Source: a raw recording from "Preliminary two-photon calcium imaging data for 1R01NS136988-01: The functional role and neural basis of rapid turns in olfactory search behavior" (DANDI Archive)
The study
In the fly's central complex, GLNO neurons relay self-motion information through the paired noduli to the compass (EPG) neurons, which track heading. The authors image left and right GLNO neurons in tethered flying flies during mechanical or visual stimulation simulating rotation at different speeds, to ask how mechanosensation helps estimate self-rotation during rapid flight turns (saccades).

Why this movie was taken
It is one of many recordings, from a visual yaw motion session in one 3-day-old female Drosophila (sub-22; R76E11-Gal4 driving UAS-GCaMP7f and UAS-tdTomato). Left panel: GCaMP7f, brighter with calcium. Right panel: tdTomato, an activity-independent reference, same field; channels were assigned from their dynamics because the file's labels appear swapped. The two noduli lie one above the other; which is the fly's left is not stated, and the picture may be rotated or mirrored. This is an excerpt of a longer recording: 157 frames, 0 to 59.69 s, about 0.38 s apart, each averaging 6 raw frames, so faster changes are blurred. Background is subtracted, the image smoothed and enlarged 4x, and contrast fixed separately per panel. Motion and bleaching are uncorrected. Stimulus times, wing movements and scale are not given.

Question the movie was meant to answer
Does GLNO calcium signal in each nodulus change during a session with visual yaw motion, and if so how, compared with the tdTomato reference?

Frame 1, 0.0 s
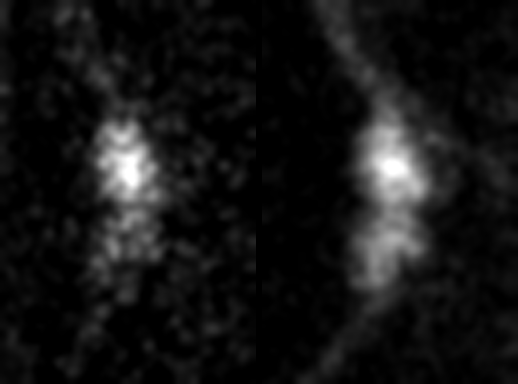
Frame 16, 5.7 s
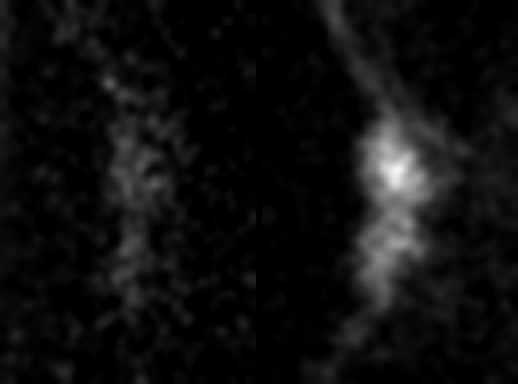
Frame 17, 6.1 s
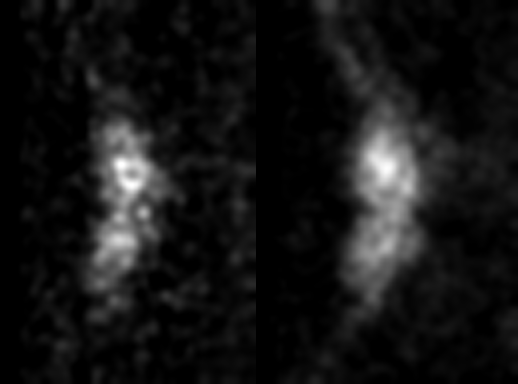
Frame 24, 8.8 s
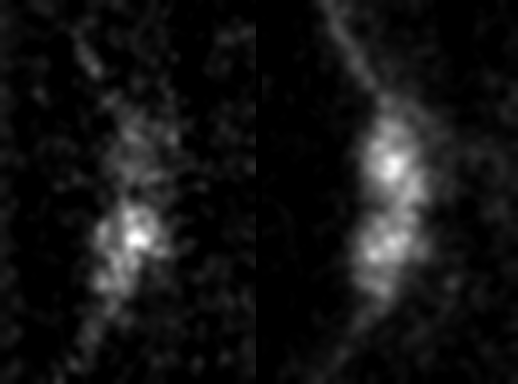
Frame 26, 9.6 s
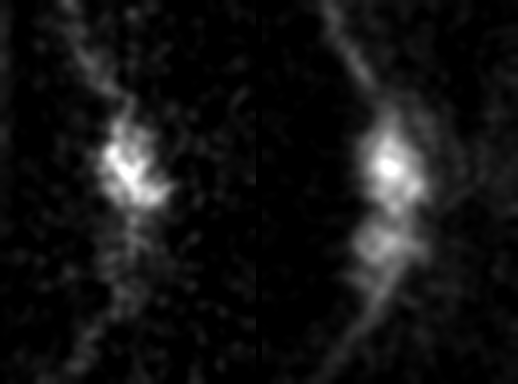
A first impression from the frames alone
The two GLNO populations mostly take turns, on top of a shared drive that varies separately. Seen: GCaMP7f is mostly opposed between the noduli (9.6 s upper, 38.6 s lower, 55.9 s upper, 57.4 s lower). Both can also be active together (6.5, 21.8, 32.1 s) or weak together (5.7, 48.2 s). Known from other work: GLNO contacts PEN neurons, which shift the EPG heading bump. Inference: the difference between sides could carry signed rotation while their sum carries something else, such as flight state, arousal or gain. A single on/off switch with strong mutual silencing would not give joint high and joint low states.

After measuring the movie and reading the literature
Fly turn-signal neurons mostly, not strictly, take turns
In all six flies imaged the two groups of cells thought to report turning to the brain's compass mostly lit up in alternation, and in five of them both were briefly strong together, but these movies cannot tell whether a separate shared signal causes those moments.

GLNO neurons are thought to tell the fly's compass about turning, one population per nodulus. The reader said the sides mostly alternate, with joint high and low moments, and proposed a separate shared drive. The two tests that would settle the cause, regression on stimulus and wingbeat and full-rate traces, cannot be run here. The description holds; the shared drive is undecided.

Seen: the noduli are anticorrelated in 6 of 6 movies (main r = -0.46, others -0.34 to -0.86), with or without tdTomato division and with other ROIs in the main movie. tdTomato varies by 7-8% per side in the main movie, and after removing GCaMP bleed-through its residual does not rise with the sum.

Seen: in the main movie both sides are high in 9 of 157 frames (5 with some ROIs) and low in 7. Both-high frames occur in 5 of 6 movies, but never in rec_16171165. At 5.7 to 6.1 s both rise from the floor within one frame; a comparable event occurs in only one other movie.

A simulated exclusive switch with off periods, calcium decay and frame averaging produces too few both-high frames in 5 of 6 movies. It uses my parameter choices, and alternation faster than the observed bouts could still be blended by the six-frame averaging. The reader was right that a simple switch fails in those five; rec_16171165 is compatible with one.

Whether a shared drive is needed is another matter. An opponent model with only private variation and one with a common drive, both fitted to the correlation, reproduce the main counts equally well. Neither reproduces the large co-rise, and neither fits three other movies, which have more joint lows and fewer joint highs. Within-state correlations are mixed. Sum tracks image motion in 2 of 6 movies, which may be behaviour or artefact; the 6 and 21 s joint highs coincide with image shifts. Sum and difference are not cleanly separable in four movies.

I prefer graded opponent signals with imperfect mirror symmetry, as the simpler account, at about 0.5. Turning as the cause is inferred.

The nearest opened paper shows flip-flopping noduli calcium in P-EN cells, the targets of GLNO, in walking flies, with a difference following angular velocity and a roughly constant total (PMC5440168). GLNO is reported second-hand to supply rotational velocity (PMC11703117, a check, citing an unopened preprint). Left as new are this opposition in flying GLNO and brief joint states. The record has no paper. Each movie is a 60 s excerpt from one fly, so no wider rate is claimed.

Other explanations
1. A separate shared drive (flight state, arousal, gain) added to the opponent signal. About 0.3. For: co-rises at 6.1 and 31.4 s; image-motion speed correlates with the sum, r 0.30 in the main movie and 0.25 in rec_16171132; within-state correlations 0.47, 0.34 and 0.41 in one state each of rec_16171149, 16171135, 16171132; model fit equal to private variation. Against: the motion link is absent in 4 of 6 movies; main within-state r is 0.12 (37 frames); it is negative in rec_16171165 (-0.52, -0.38) and -0.31, -0.40 in one state each of 16171139 and 16171132. Joint low states alone would also be expected from pauses of both sides.

2. Strict alternation faster than the 0.38 s frames, blended by averaging and calcium decay. About 0.12. Against: a switch with the observed bout lengths fails in 5 of 6 movies. Not excluded: faster alternation, which needs the 15.7 Hz frames and perhaps a faster sensor. rec_16171165 is compatible with a strict switch of variable strength.

3. Motion, focus, display or bleed-through making the opposition or joint states. About 0.03. Against: 7-8% tdTomato variation, and opposition unchanged without normalisation or with other ROIs. Motion may contribute to the 6 and 21 s joint highs, and ROI or normalisation choice moves the count from 9 to 5.

4. Stimulus onset or offset acting on both sides. About 0.05; a form of rival 1, not testable without stimulus times.

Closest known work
Nearest opened: PMC5440168 (Turner-Evans 2017; passages opened). Same: left and right noduli calcium shows 'apparent flip-flopping'; the difference follows angular velocity (R 0.65 +/- 0.14, N=10); responses largely indifferent to forward speed; left and right tuning mirror-symmetric yet overlapping; total P-EN activity described as roughly constant in walking. Differs: P-EN neurons, the targets of GLNO, in flies walking in darkness. Left as new: the same opposition in GLNO in flight, and brief joint highs and lows.

PMC11703117 (locust model; passages opened) cites Hulse 2023 (bioRxiv; not found by search, not opened) for GLNO giving rotational velocity to P-EN, mainly from motor signals, alternatively visual. Same cell type, second-hand; it may already show opposition or joint states, unchecked.

PMC9477501 (connectome; passages opened): 4 GLNO cells, input to PEN. Anatomy only.

PMC10175609 (locust; passages opened): proposes that GLNO innervating one NO might be excited or inhibited with turn direction. No GLNO recording.

PMC7793622 (passages opened): another nodulus input, LNa, tuned to airflow direction. Different cell and stimulus.

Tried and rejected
- My earlier argument that joint states being rarer than in shifted traces speaks against a shared drive: withdrawn, because opponent models with and without a common drive behave alike.
- Calcium tails at switches as the source of joint highs in the main movie: the switch-triggered sum is flat (0.88-1.02) and simulated tails are too few. In rec_16171135, 16171132 and 16171165 the sum does rise near switches (to 1.12, 1.03, 1.06), so tails or overlap may add there.
- Separability of sum and difference as general: difference features explain 7% of sum variance in the main movie and 13% in rec_16171135, but 34-44% in the other four.
- Stimulus period: strongest bin of the main difference is 6.0 s with 13% of power; no locking claimed. rec_16171165 has 44% at 12 s, unexplained.
- Discrete joint states: two Gaussian clusters fit the main movie best, with no separate joint-high or joint-low cluster.
- Focus change: residual tdTomato is not positively related to the main sum.
- Within-state test: 118 of 157 main frames lie near a switch and the lower-dominant state keeps only 2.
- Image shift correlates with the side difference in several movies; bleed-through into the alignment panel may cause this.

